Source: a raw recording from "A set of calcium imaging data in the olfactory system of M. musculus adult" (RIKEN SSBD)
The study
In vivo two-photon GCaMP imaging of the adult mouse olfactory system, from sensory neurons to mitral/tufted cells, comparing activity during nasal airflow (natural breathing, artificial sniffing or continuous flow) and during odors at several dilutions.

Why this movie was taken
It is one recording of many, not chosen for what it shows. It films olfactory bulb glomeruli; the labelled structures are inferred to be mitral/tufted cell dendrites. GCaMP brightens when calcium rises; its variant and the mouse line are not given. The odor is benzaldehyde 1:2000 (inferred from the label 'bz2000'), under artificial sniffing at one cycle per 0.6 s (inferred). Stimulus times are not recorded; onset near 43 s is inferred from other trials of the series, and offset is unknown. Both panels show the same 509 x 24 µm strip, 0.66 µm per displayed pixel. Top: fluorescence in gray, lightly smoothed. Bottom: dF/F against the 36-41 s mean, blurred by 4 µm: black no change, red +30%, yellow +80%, white +150% or more, blue -25%, cyan -50%. Each of 264 frames averages 3 scans, 0.106 s apart, covering 36.0-63.9 s of a 70 s recording. Detector offset, motion and bleaching are not corrected, so drift can mimic signal changes.

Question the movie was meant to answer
Does calcium in this strip change during the odor trial and, if so, where, when, in which direction, and with any relation to the sniff cycle?

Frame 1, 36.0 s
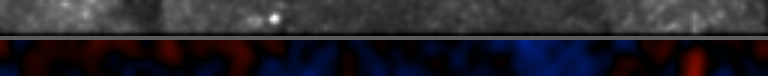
The strip crosses the glomerular layer of the olfactory bulb, where axons of sensory neurons expressing the same odorant receptor converge on the dendritic tufts of mitral and tufted cells. Glutamate from those axons depolarizes the tufts, and calcium enters them through glutamate receptors and voltage-gated channels. Periglomerular and granule cells inhibit the same output neurons, so an odor can raise calcium in one glomerulus and lower it in another. Airflow alone can also drive sensory neurons, some of which respond to mechanical force, so each artificial sniff may pace activity before any odor arrives. The trial asks what benzaldehyde adds to or removes from that state.

This frame precedes the inferred odor onset and belongs to the baseline itself. GCaMP marks finely textured neuropil, brighter toward both ends and probably dendritic tufts, with a dim gap near one end that could be a vessel or a border between glomeruli. A compact bright spot a few micrometres wide may be a small soma or a dendrite seen end-on. Calcium sits near its mean, with weak, patchy deviations: a broad modest dip in one stretch of neuropil and a small rise within the brighter neuropil beyond it. Sniff-phase activity, spontaneous firing or noise could each explain these, and one frame cannot separate them.

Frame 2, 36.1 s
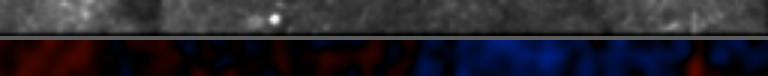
The output-neuron tufts are still in their pre-odor state, with no clear calcium event in this tenth of a second. The modest dip persists in the same stretch of neuropil and now reaches into the tissue on both sides, while the brighter neuropil at the opposite end sits slightly above its mean. The small rise within the far bright neuropil has shrunk but remains.

A dip that recurs in the same place is less likely to be pure pixel noise, but two frames cannot establish a rhythm. If it is biological, these tufts may be between sniff-driven inputs while the other end is nearer its peak, as glomeruli can follow airflow at different phases. However, GCaMP usually takes several tenths of a second to dim after calcium falls, so such a quick spread could also come from slight tissue movement in depth. The compact bright spot holds its place, arguing against a large sideways shift. Whether the dip reverses within the 0.6 s cycle will be the useful test.

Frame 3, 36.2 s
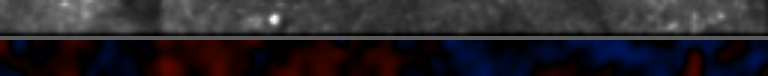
The output-neuron tufts remain near their pre-odor calcium level, and the dip is already fading. The neuropil that had sat below its mean moves back toward it, most clearly in the middle of that stretch, with only patches still low. The tissue between the dim gap and the middle of the strip is now slightly above its mean, while the bright neuropil beyond the gap loses some of its small excess. The tiny rise within the opposite bright neuropil persists.

An upward recovery in a tenth of a second is compatible with fresh sensory input, because GCaMP brightens faster than it dims, so a new airflow-driven volley could be arriving here. The same change would also follow if the tissue returned to its earlier depth, or from frame-to-frame noise, since the shifts are no larger than those seen before. A partial reversal within 0.2 s fits a sniff rhythm but does not show one; it would have to recur every 0.6 s.

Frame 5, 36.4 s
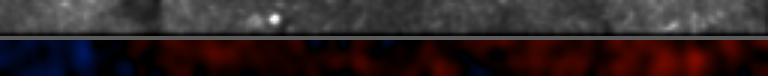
The output-neuron tufts at the two ends of the strip have swapped states before the inferred odor onset. The stretch that was dipping has passed its baseline mean over two successive frames, and calcium signal is now modestly raised, by about 5%, from the middle of the strip into the bright neuropil at that end, most strongly around the small persistent rise. Beyond the dim gap, the opposite neuropil has slid below its mean.

The reversal takes about 0.3 s from the earlier opposite pattern, roughly half a sniff cycle. It would fit a volley of airflow-driven glutamate reaching one group of glomeruli while input to another wanes or is inhibited, though one swing does not make a rhythm. The far end's fall is only about 8% spread over 0.3 s, gradual enough for calcium clearance. The rise crosses much of the strip without clear glomerular borders, as slight tilting could also produce, but neither the compact spot nor the dim gap changes in brightness beyond its noise, which weakens that reading. A sniff-locked source predicts a return to the dip by about 36.7 s.

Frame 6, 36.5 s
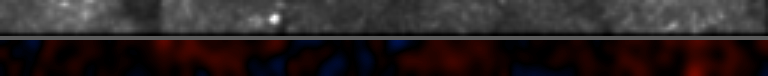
The output-neuron tufts are giving up their opposed pattern and drifting back toward their pre-odor mean. Beyond the dim gap, the neuropil that had fallen about 3% below its mean recovers to it. At the other end the formerly raised stretch drops from about 6% to near its mean, while the bright outer neuropil loses only part of its excess, from about 7% to 4%, and keeps its small persistent rise. Mid-strip neuropil and the tufts between the gap and the spot still sit about 4% up.

Fresh sensory input could lift the recovering tufts, while calcium clearance lowers the others: falls of a few percent in a tenth of a second need no unusually fast decay. The territories also move at different rates, and the compact spot stays equally bright within its noise, so tissue movement need not be invoked, though it is not excluded. The decline is in the direction a sniff rhythm predicts, but the original dip has not returned, so the test at about 36.7 s remains open.

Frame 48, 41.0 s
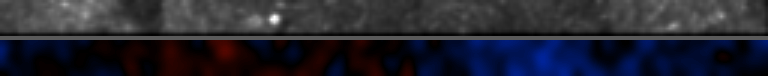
The output-neuron tufts already follow the artificial sniff before the inferred odor onset. Calcium in the mid-strip lobe, the dim neuropil beyond it and the far bright neuropil rises and falls by about 5-10% every 0.6 s, and the dip did return on time near 36.7 s. The end beyond the dim gap pulses weakly and nearly in opposite phase. Airflow probably drives this, since sensory axons and output neurons lock to sniffing without odor [PMC7378796]. The compact spot and the dim gap show no clear pulse at that rhythm, which makes tissue movement a poor source.

On top of this rhythm, a patch of dim neuropil about 50 µm wide, between mid-strip and the far bright neuropil, has stayed below its mean since about 40.2 s. Its pulse near 40.5 s reached only about 4% below baseline, and it then sank to about 12% below as the neighbouring lobe and outer neuropil entered their own trough. A weakened sniff in one glomerulus, from reduced sensory drive or periglomerular inhibition, would fit. Benzaldehyde should not be credited with it.

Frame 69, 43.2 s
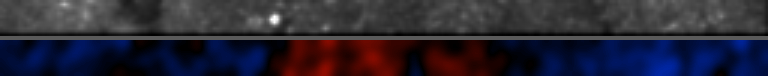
The output-neuron tufts now show a bounded calcium rise close to the inferred odor onset, but it is too new to credit to benzaldehyde. From the compact spot to just beyond mid-strip, neuropil goes from near its mean to about 10% above it within about 0.1 s, with foci higher. Two lobes, roughly 85 and 55 µm long, meet at a narrow unraised seam, as neighbouring glomeruli might, while tufts toward both ends sit below baseline.

So fast a rise fits sensory axons releasing glutamate together, from a sniff carrying the first odor or from airflow alone. The adjoining dim patch that had dipped at 41.0 s has since rejoined the sniff rhythm, pulsing again at 42.9-43.0 s and then falling back, so its earlier dip was not lasting inhibition. Its rise belongs to the pre-odor rhythm, whereas the lobe beside the spot had barely pulsed until now. The outer neuropil is due a trough; the end beyond the gap fell to about 6-7% below its mean at 42.9 s, slightly ahead of this rise, from sniff phase, inhibition or drift. An odor response should outlast this frame or return with later sniffs.

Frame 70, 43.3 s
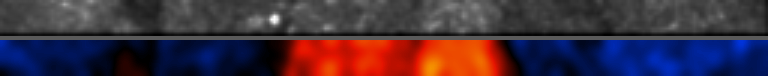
The output-neuron tufts in two neighbouring territories are now strongly activated, probably by a synchronous volley of glutamate from sensory axons carrying the first benzaldehyde. Within 0.1 s the lobe beside the compact spot climbs to about 30% above baseline. The lobe beyond it, weaker a frame ago, overtakes it at about 45%, and its textured neuropil becomes visible in the raw fluorescence. Both outer borders stay sharp and nearly fixed, and the compact spot has not moved, so depth movement is a poor explanation for this rise.

The different rates fit two glomeruli receiving inputs of different strength or timing. The narrow seam between them has risen too, so it may have been a late part of one glomerulus or may now be blurred by light from its neighbours; the border remains unproven. As the centre surges, the outer neuropil deepens from about 9% to 13% below baseline, lower than its pre-odor sniff troughs, which reached about 8%. A trough was due here, so suppression is suggested but not yet separable from the rhythm. The end beyond the gap deepens only slightly.

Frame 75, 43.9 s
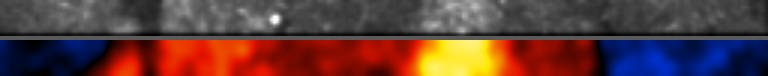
The output-neuron tufts are recruited territory by territory within one sniff-length interval. The lobe beside the compact spot peaks first, near 43.3 s, and sinks to about 20% above baseline by 43.9 s, while the lobe beyond it climbs to roughly 100% near 43.6 s and stays high. These separate time courses now favour two glomeruli, strengthening the border left unproven at 43.3 s.

About 0.1 s after that first peak, two low territories reverse: the neuropil between the dim gap and the spot rises to about 50%, and the formerly dim patch to about 30%. Both peak near 43.6 s and then ease. A small patch across the gap rises with them. The earliest lobe is not the strongest, so the order probably reflects glomerulus-specific sensory input and local inhibition, with benzaldehyde the likely drive.

The outer neuropil does the opposite. It stays about 9-13% below baseline and misses the sniff pulse due near 43.6 s, behind a sharp border with the excited patch. That is a real suppression of its airflow rhythm, from interglomerular inhibition or from weaker sensory input; elsewhere, suppressed output-neuron calcium was nearly always accompanied by reduced glutamate signal [PMC8059884].

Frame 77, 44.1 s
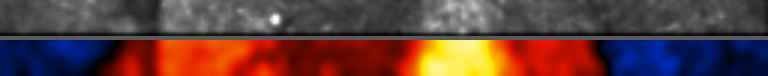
The output-neuron tufts in the two territories that joined last are being driven again, about 0.5 s after their first peak. The formerly dim patch sinks to about 15% above baseline, then climbs to about 25% in a single frame, while the neuropil between the gap and the compact spot firms up from about 27% to 40%. Having also risen at 42.9–43.0 s and near 43.6 s, the patch shows intervals close to the 0.6 s sniff cycle. The pre-odor rhythm therefore seems to carry on with larger pulses, though this rise is only one frame old.

The strongest lobe dips only from about 104% to 93% and regains 100%, as sustained input or GCaMP decay bridging sniffs would produce. The lobe beside the spot, first to peak, keeps fading to about 15% when a second peak was due. Its input may be adapting or held down by local inhibition. The small patch across the gap also fades. The outer neuropil, still about 10% below baseline, has now missed one full sniff pulse.

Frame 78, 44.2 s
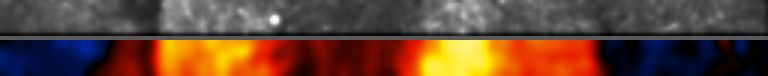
The output-neuron tufts in the two late-joining territories complete a second rapid climb, strengthening the case for sniff-paced sensory input. The neuropil between the gap and the compact spot rises from about 45% to 60-65% above baseline, and the formerly dim patch from about 30% to 40-45%, at least matching their peaks near 43.6 s. That interval is close to the 0.6 s cycle, and they rise together with steady borders, as expected if one benzaldehyde-laden sniff drove both sets of sensory axons. Whether this is the new peak is not yet known.

The strongest lobe holds near 100%, perhaps close to its ceiling or bridged by slow GCaMP decay. The lobe beside the spot stays near 15%, so the new volley barely re-excites it, consistent with adaptation or local inhibition.

Beyond the patch, the low outer neuropil jumps most of the way back to its mean, while the opposite end stays low. Bleaching alone cannot explain that reversal; weak input, waning inhibition or slight movement could.

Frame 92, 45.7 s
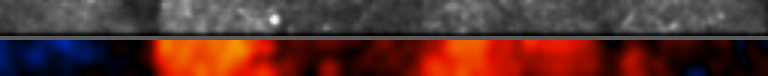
The output-neuron tufts are still responding, and benzaldehyde's drive now comes as sniff-paced bursts in which territories crest at different moments. The strongest lobe fell to about 42% above baseline by 45.0 s, rebounded to about 73% by 45.3 s, and is now near 36%. The neuropil between the gap and the compact spot peaks about 0.1 s later, near 70%; its crests at 44.3, 44.8 and 45.4 s follow the 0.6 s cycle, the latter two stronger than the first, while the formerly dim patch keeps similar timing. The strongest lobe's falling peaks fit adapting sensory axons or growing local inhibition.

Its 0.3 s decline corrects the idea that slow GCaMP decay bridges its sniffs; calcium clears visibly between volleys.

The outer neuropil beyond the patch has regained its sniff pulse after the early suppression, swinging at its latest crest from about 6% below its mean to 10% above, with a small focus higher. In another trial, increased airflow without odor drives this same neuropil strongly, so returning sensory input is likelier than movement. The opposite end stays low throughout, as suppression or baseline drift would produce.

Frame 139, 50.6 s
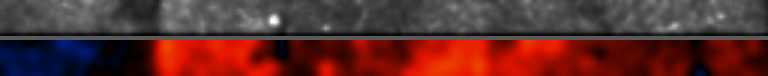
The output-neuron tufts still follow sniff-paced drive about 7 s after the inferred onset, but its distribution and timing have shifted. The strongest lobe leads the main territories: from about 40% above baseline at 50.1 s it falls to near 12% by 50.5 s, then climbs to about 35% in one frame. The neuropil between the gap and the spot, with the formerly dim patch, peaks about 0.1 s later, and the outer neuropil follows at 50.3 s. Before odor the strongest lobe and the outer neuropil crested together; now the lobe is about 0.15 s ahead. Odor-carrying input has apparently advanced one glomerulus within the sniff, while the outer crest comes somewhat later.

The strongest lobe's peak is well below its early 100%, as adapting sensory axons or growing inhibition would produce. The outer neuropil has gained, peaking near 25-30% and staying slightly above baseline between volleys. Its ordered delay makes sensory input more plausible than movement. The first-responding lobe beside the spot is weak but clearly sniff-paced, swinging between about 7% and 15% and cresting as early as the strongest lobe. The opposite end remains low, from suppression or drift.

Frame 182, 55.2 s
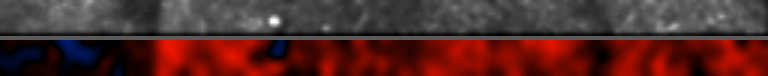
The output-neuron tufts are still driven by each sniff about 12 s after the inferred onset, but territories now vary independently. Within one cycle, the strongest lobe and the neuropil between the gap and the spot climb from about 10% above baseline at 54.7 s to about 40% at 55.0 s, mostly in one 0.1 s step, then fall to about 20% by 55.2 s. The strongest lobe's peaks have stayed near 40% since about 50 s, so its early adaptation or inhibition seems to have reached a balance with sensory input. The neuropil between the gap and the spot is less steady: its crests sink to about 25% near 51.8 s, recover to 44% near 53 s and reach only 21% near 54.3 s, a sniff to which the strongest lobe responded fully. Local inhibition or a changing sensory volley could gate one glomerulus; strip-wide movement could not.

The outer neuropil dips as the others rise and peaks about 0.1 s later, near 20%, keeping its delay. The lobe beside the spot has strengthened, its crests growing from about 13% to 22-24%, with a small focus and a nearby process pulsing higher. The opposite end stays slightly low and no deeper, which argues against steady bleaching.

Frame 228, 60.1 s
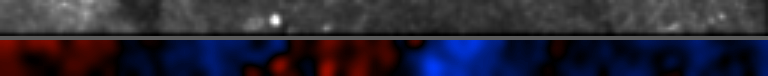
The output-neuron tufts lost their strong benzaldehyde response between about 55.2 and 55.5 s, probably because the odor ended or cleared, and the most strongly driven territory swung straight below its pre-odor state. The former strongest lobe crosses baseline at 55.5 s, reaches about 15% below by 56.3 s and holds there to 60.1 s within nearly the same borders, almost without sniff pulses. Such a confined, steady undershoot is hard to blame on general drift or bleaching. Lingering local inhibition, reduced sensory release or calcium-activated potassium currents after firing could each cause it.

The neuropil between the gap and the compact spot is only slightly low, and the lobe beside the spot edges up to about 5% after 59 s. The formerly dim patch and outer neuropil do not stop with the others: both crest again near 55.6 s at about 22%, and the outer neuropil still reaches about 19% near 57.4 s before returning to swings of pre-odor size. These are the airflow-sensitive territories, so continuing airflow probably paces them.

The end beyond the gap returns to baseline by 55.7 s, as the response ends, and later pulses above it. Recovery locked to that moment makes odor-related suppression likelier than bleaching.

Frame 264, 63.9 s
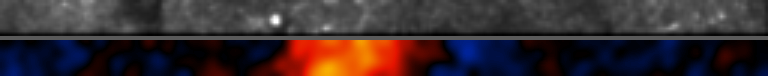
The output-neuron tufts beside the compact spot are strongly active again, alone and late. Their territory, the first to respond at 43.2 s, climbed sniff by sniff after 60.1 s, with crests near 18% at 60.4 s, 30% at 61.6 s, 39% at 62.1 s and 42% at 63.2 s, within nearly its original borders and with a thin process standing out in raw fluorescence. Movement is unlikely, since the spot holds its place and neighbours stay near or below their means. So this lobe's earlier fading was not lasting adaptation.

Calcium here eases to about 30% by 63.6 s and regains 40% by 63.9 s, a shallow sniff-paced modulation on a rising plateau. Rebound after inhibition by the stronger glomeruli is plausible. Alternatively, these may be the most sensitive sensory axons, blocked or inhibited at full odor concentration but driven as benzaldehyde washes out. In another trial the same territory rose by about 10% within 1-2 s after increased airflow ended, without odor, which favours a circuit or airflow rebound over an explanation that needs odor. A spontaneous burst or new stimulus is also possible.

The former strongest lobe remains about 5-10% low, a partial recovery that favours slow aftereffects of its own activation.

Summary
In the olfactory bulb, sensory axons release glutamate onto mitral/tufted tufts, local interneurons inhibit them, and GCaMP reports the resulting calcium. Before about 43 s, several territories already pulsed by about 5-10% with each 0.6 s sniff. At 43.2-43.3 s, two neighbouring territories, probably separate glomeruli, brightened sharply. The lobe beside the compact spot peaked first, and the lobe beyond it reached about 100% above baseline. By 43.6 s the neuropil between the gap and the spot and the formerly dim patch had joined. The outer neuropil was first suppressed, losing its pulse and sitting about 10% low until 44.1 s, then regained it.

Benzaldehyde probably drove this through sniff-paced volleys. The strongest lobe's crests fell to about 40% by 50 s and then held, as adaptation or growing inhibition would produce. Most of the response was lost at 55.2-55.5 s, probably the end or clearance of odor, while airflow-sensitive outer neuropil pulsed for another 2 s. The strongest lobe undershot baseline, and the first lobe rose again from about 60 s.

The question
The movie answers largely. Calcium rises across bounded territories from 43.2 s to about 55.4 s, by up to about 100%, in pulses locked to the 0.6 s sniff period. The rhythm is already present before odor in the strongest lobe, the patch and the outer neuropil. The compact spot and dim gap show no clear rhythm then, so movement is an unlikely source. Without an airflow trace, absolute phase is unknown. Decreases also occur: the outer neuropil at 43.2-44.1 s, the end beyond the gap by about 5% from 42.9 s until the response ends, and the strongest lobe afterward. The timing favours odor-related suppression over bleaching. In a trial of the same strip with more airflow and no odor, the patch and outer neuropil respond most and the strongest lobe only weakly. Airflow alone therefore does not reproduce this pattern, though benzaldehyde as cause remains inferred.

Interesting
1. The lobe beside the spot responds first, fades, then climbs sniff by sniff to about 40% after 60 s. This could be rebound from inhibition, or sensitive sensory axons blocked at higher concentration. A smaller rise after airflow alone ended favours the former. I am confident of the event, not the cause. Repeated trials and a dilution series with recorded stimulus times would test it.

2. The strongest lobe crests with the outer neuropil before odor but leads it by about 0.15 s during odor; increased airflow alone leaves them together. Odor may thus shift the sniff phase of a glomerulus. I am moderately confident: the lag is one to two frames but holds over many sniffs. Imaging axons and tufts with recorded airflow would separate input timing from bulb processing.

3. The strongest lobe undershoots by about 15% from 56.3 to 60 s and partly recovers by 63.9 s. In the airflow trial the undershoot instead falls on the patch and outer neuropil, the territories most driven there. It therefore seems to follow strong activation, through lingering inhibition, reduced release or potassium currents. Axonal imaging and local GABA-receptor block would test it.

